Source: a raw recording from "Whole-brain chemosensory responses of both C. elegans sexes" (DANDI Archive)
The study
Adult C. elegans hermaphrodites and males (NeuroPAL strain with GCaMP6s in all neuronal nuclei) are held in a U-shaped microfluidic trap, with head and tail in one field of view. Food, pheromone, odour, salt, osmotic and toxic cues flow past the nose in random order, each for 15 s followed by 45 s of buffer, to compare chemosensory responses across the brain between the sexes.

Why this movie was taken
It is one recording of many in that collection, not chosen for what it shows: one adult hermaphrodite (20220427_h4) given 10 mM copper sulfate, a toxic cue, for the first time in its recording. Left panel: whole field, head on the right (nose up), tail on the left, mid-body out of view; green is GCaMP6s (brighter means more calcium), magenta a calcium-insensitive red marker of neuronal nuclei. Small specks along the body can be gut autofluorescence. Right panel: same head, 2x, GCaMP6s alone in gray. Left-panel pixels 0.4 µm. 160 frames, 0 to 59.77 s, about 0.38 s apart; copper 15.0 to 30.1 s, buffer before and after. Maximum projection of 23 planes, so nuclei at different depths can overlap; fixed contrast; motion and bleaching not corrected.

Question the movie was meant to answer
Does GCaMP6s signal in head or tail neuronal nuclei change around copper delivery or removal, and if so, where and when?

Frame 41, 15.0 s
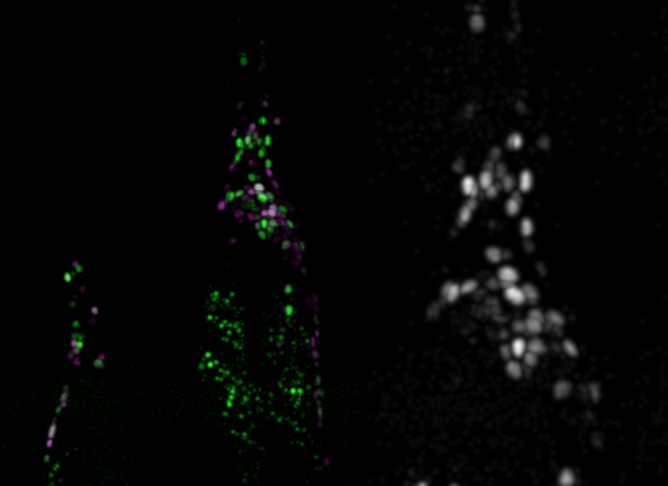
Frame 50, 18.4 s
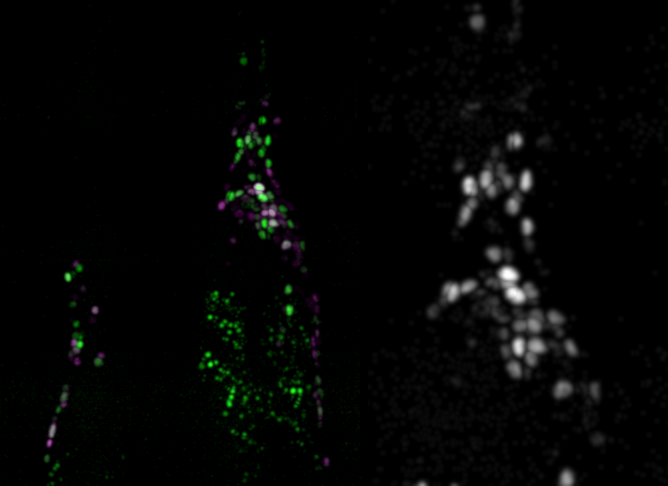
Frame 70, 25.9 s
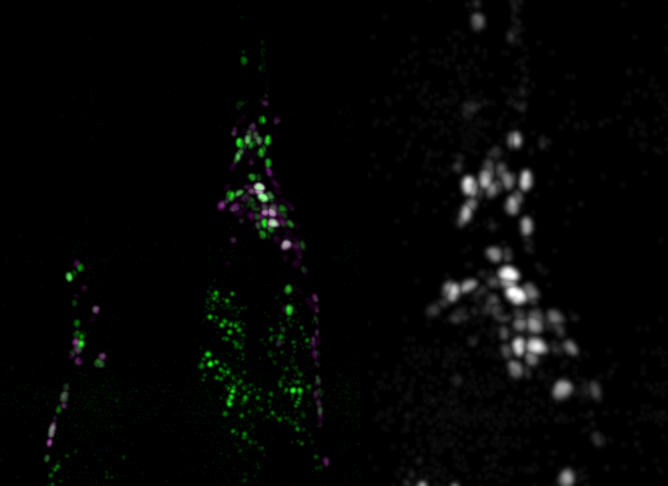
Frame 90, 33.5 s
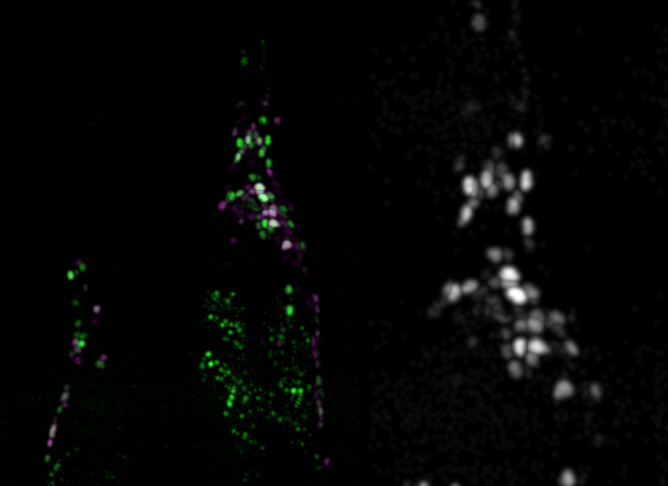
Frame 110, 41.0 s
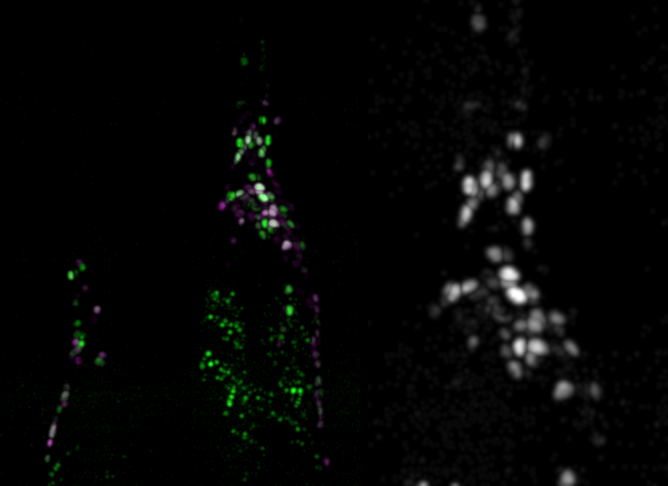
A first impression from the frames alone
The supposedly calcium-insensitive marker behaves like the more dynamic calcium channel. Frames: recruited nuclei turn pale in the overlay because the marker rises with GCaMP6s, and faders lose marker too; the notes measured a roughly fourfold marker rise in the first cell while GCaMP6s had nearly doubled, so the marker change is larger. Many nuclei bright in the displayed GCaMP6s channel hold nearly constant for a minute, as a structural marker would. Inference: the channels may be exchanged, with some calcium signal bleeding into the other, rather than simply mixed. If so, the enlarged panel would understate calcium changes and hide cells visible only in the overlay. The gut specks do not settle this.

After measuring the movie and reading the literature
Calcium and marker colours look swapped in movies
In all six worm movies checked, the colour labelled as a constant marker usually changes more than the colour labelled as calcium (84 of 102 active head nuclei), so the two labels were probably exchanged when the movies were made, though the microscope's channel settings could not be checked.

What could not be tested comes first: the channel order, the filters and single-label worms were not available. The record's indicator fields are blank and its wavelengths zero. That the labels are exchanged is an inference from pixel behaviour.

A calcium sensor in neuronal nuclei should rise and fall with activity; a red marker should stay put. Here the labels behave the other way round. The first nerve-ring nucleus goes from 11.7 to at least 57.6 raw units in the supposed marker, about fivefold, but from 3.96 to 12.91 in the GCaMP panel. Fading nuclei lose both colours. With equal brightness floors, the 'marker' has the larger relative change in 84 of 102 active head nuclei over six movies, 11 of 13 in this one. Eighteen go the other way. Among strongly correlated nuclei the margin is smaller, 59 of 85, and one movie is a tie at 6 of 13.

Co-variation could simply mean GCaMP leaking into red, so I asked which way the leak runs. Green moves about 0.06 units per magenta unit, also in the separate gray panel, so overlay mixing is not the cause. If green were the source, bright green nuclei would have to be very bright in magenta; 124 of 132 have less than half of what is needed. The gray head panel agrees at every cut-off, from 107 of 123 to 48 of 48. The opposite leak is not perfect either: 24 of 268 nuclei have too little green, and regression intercepts are mixed.

The pattern appears in six of six movies, both sexes, with copper, salt and odour; these six are all I can speak for. Head drift is under 2 px. Maximum projection can stack nuclei and could produce exceptions, but it treats each channel separately and does not by itself make the marker the more active one. A few nuclei remain unexplained, such as a tail region where green rises as magenta falls. Gut specks look green, which is awkward, though they are faintly present in magenta.

An exchanged assignment with slight bleed-through is the best explanation, about 88%. Mixed channels without a swap remain possible, since related worms carry several extra fluorophores (PMC11228852). Papers read treat the red channel as static.

This is a probable labelling artefact, not biology. Its use is practical: readings from the green or gray panel of these renderings probably understate calcium responses. The source paper was not found, and nothing here shows its own analysis is wrong.

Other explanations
(a) Both channels mix calcium and static colour with no swap, e.g. CyOFP or mNeptune lighting the nominal GCaMP channel. About 6%. For: such worms carry tagRFP-T, tagBFP2, cyOFP and/or mNeptune (PMC11228852, a check, for AML462). Against: the nominal GCaMP channel would have to be mostly static with a small calcium share. Pixels alone cannot fully separate this from a swap.

(b) Labels correct, GCaMP leaking into the red marker. About 4%. For: co-variation, 8 of 132 nuclei compatible. Against: 124 of 132 lack the magenta required, and the marker moves more in 84 of 102.

(c) Motion, focus or bleaching as main cause. <1%. For: some tail ROIs move, 6-8 px centroid range. Against: head shift at most 1.8 px, neighbours rising and falling at once, six animals.

(d) Projection, averaging or excerpting. <1% as sole cause. Maximum projection over 23 planes can stack a static green nucleus on a dynamic magenta one and so create offsets, discordant nuclei and some exceptions. It works on each channel separately, so it does not explain the excess in 84 of 102 nuclei. Smoothing 1 px and a 60 s excerpt would affect both channels.

(e) Overlay mixing. <1%: same slope in the gray panel.

(f) Green-to-red photoconverted GCaMP. <1%: its calcium sensitivity is reduced (PMC4575167), opposite to this.

(g) A truly calcium-dependent red marker. <1%.

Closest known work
Nearest: PMC11228852 (TWISP; opened at passages). Same: NeuroPAL-derived worms with GCaMP6s, tagRFP-T and combinations of tagBFP2, cyOFP, mNeptune, segmented on tagRFP-T, so a static red channel with unequal nuclei is expected. Differs: no exchange or leak measured in passages read. What is left as new is only a labelling caveat about these six renderings, not biology.

PMC9518861 (TMAC; opened at passages): models red as activity-independent, sharing only motion with green; these displays appear to break that assumption. No exchange discussed in passages read.

PMC12912725 (opened at passages): expects tagRFP brightness to stay static, as the green layer mostly does here. Different strain.

PMC4575167 (opened at passages): red-converted GCaMP stays calcium-responsive with reduced sensitivity; here the red-labelled channel is the more sensitive.

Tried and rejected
Magenta first scaled to 255, giving slopes near 0.105; it tops out at 165, so redone. Median range/mean over all nuclei did not separate the channels (main 0.41 magenta, 0.46 green); dim green nuclei are noisy (inference), so it was replaced by brightness-gated tests. The first count of varying nuclei (23 against 10) used unequal floors; redone with equal floors and paired nuclei. Intercepts were mixed and not relied on. Guessed PMC id was an unrelated paper. A check was a syntax error. Discordant nuclei inspected; several are moving tail ROIs, not all.

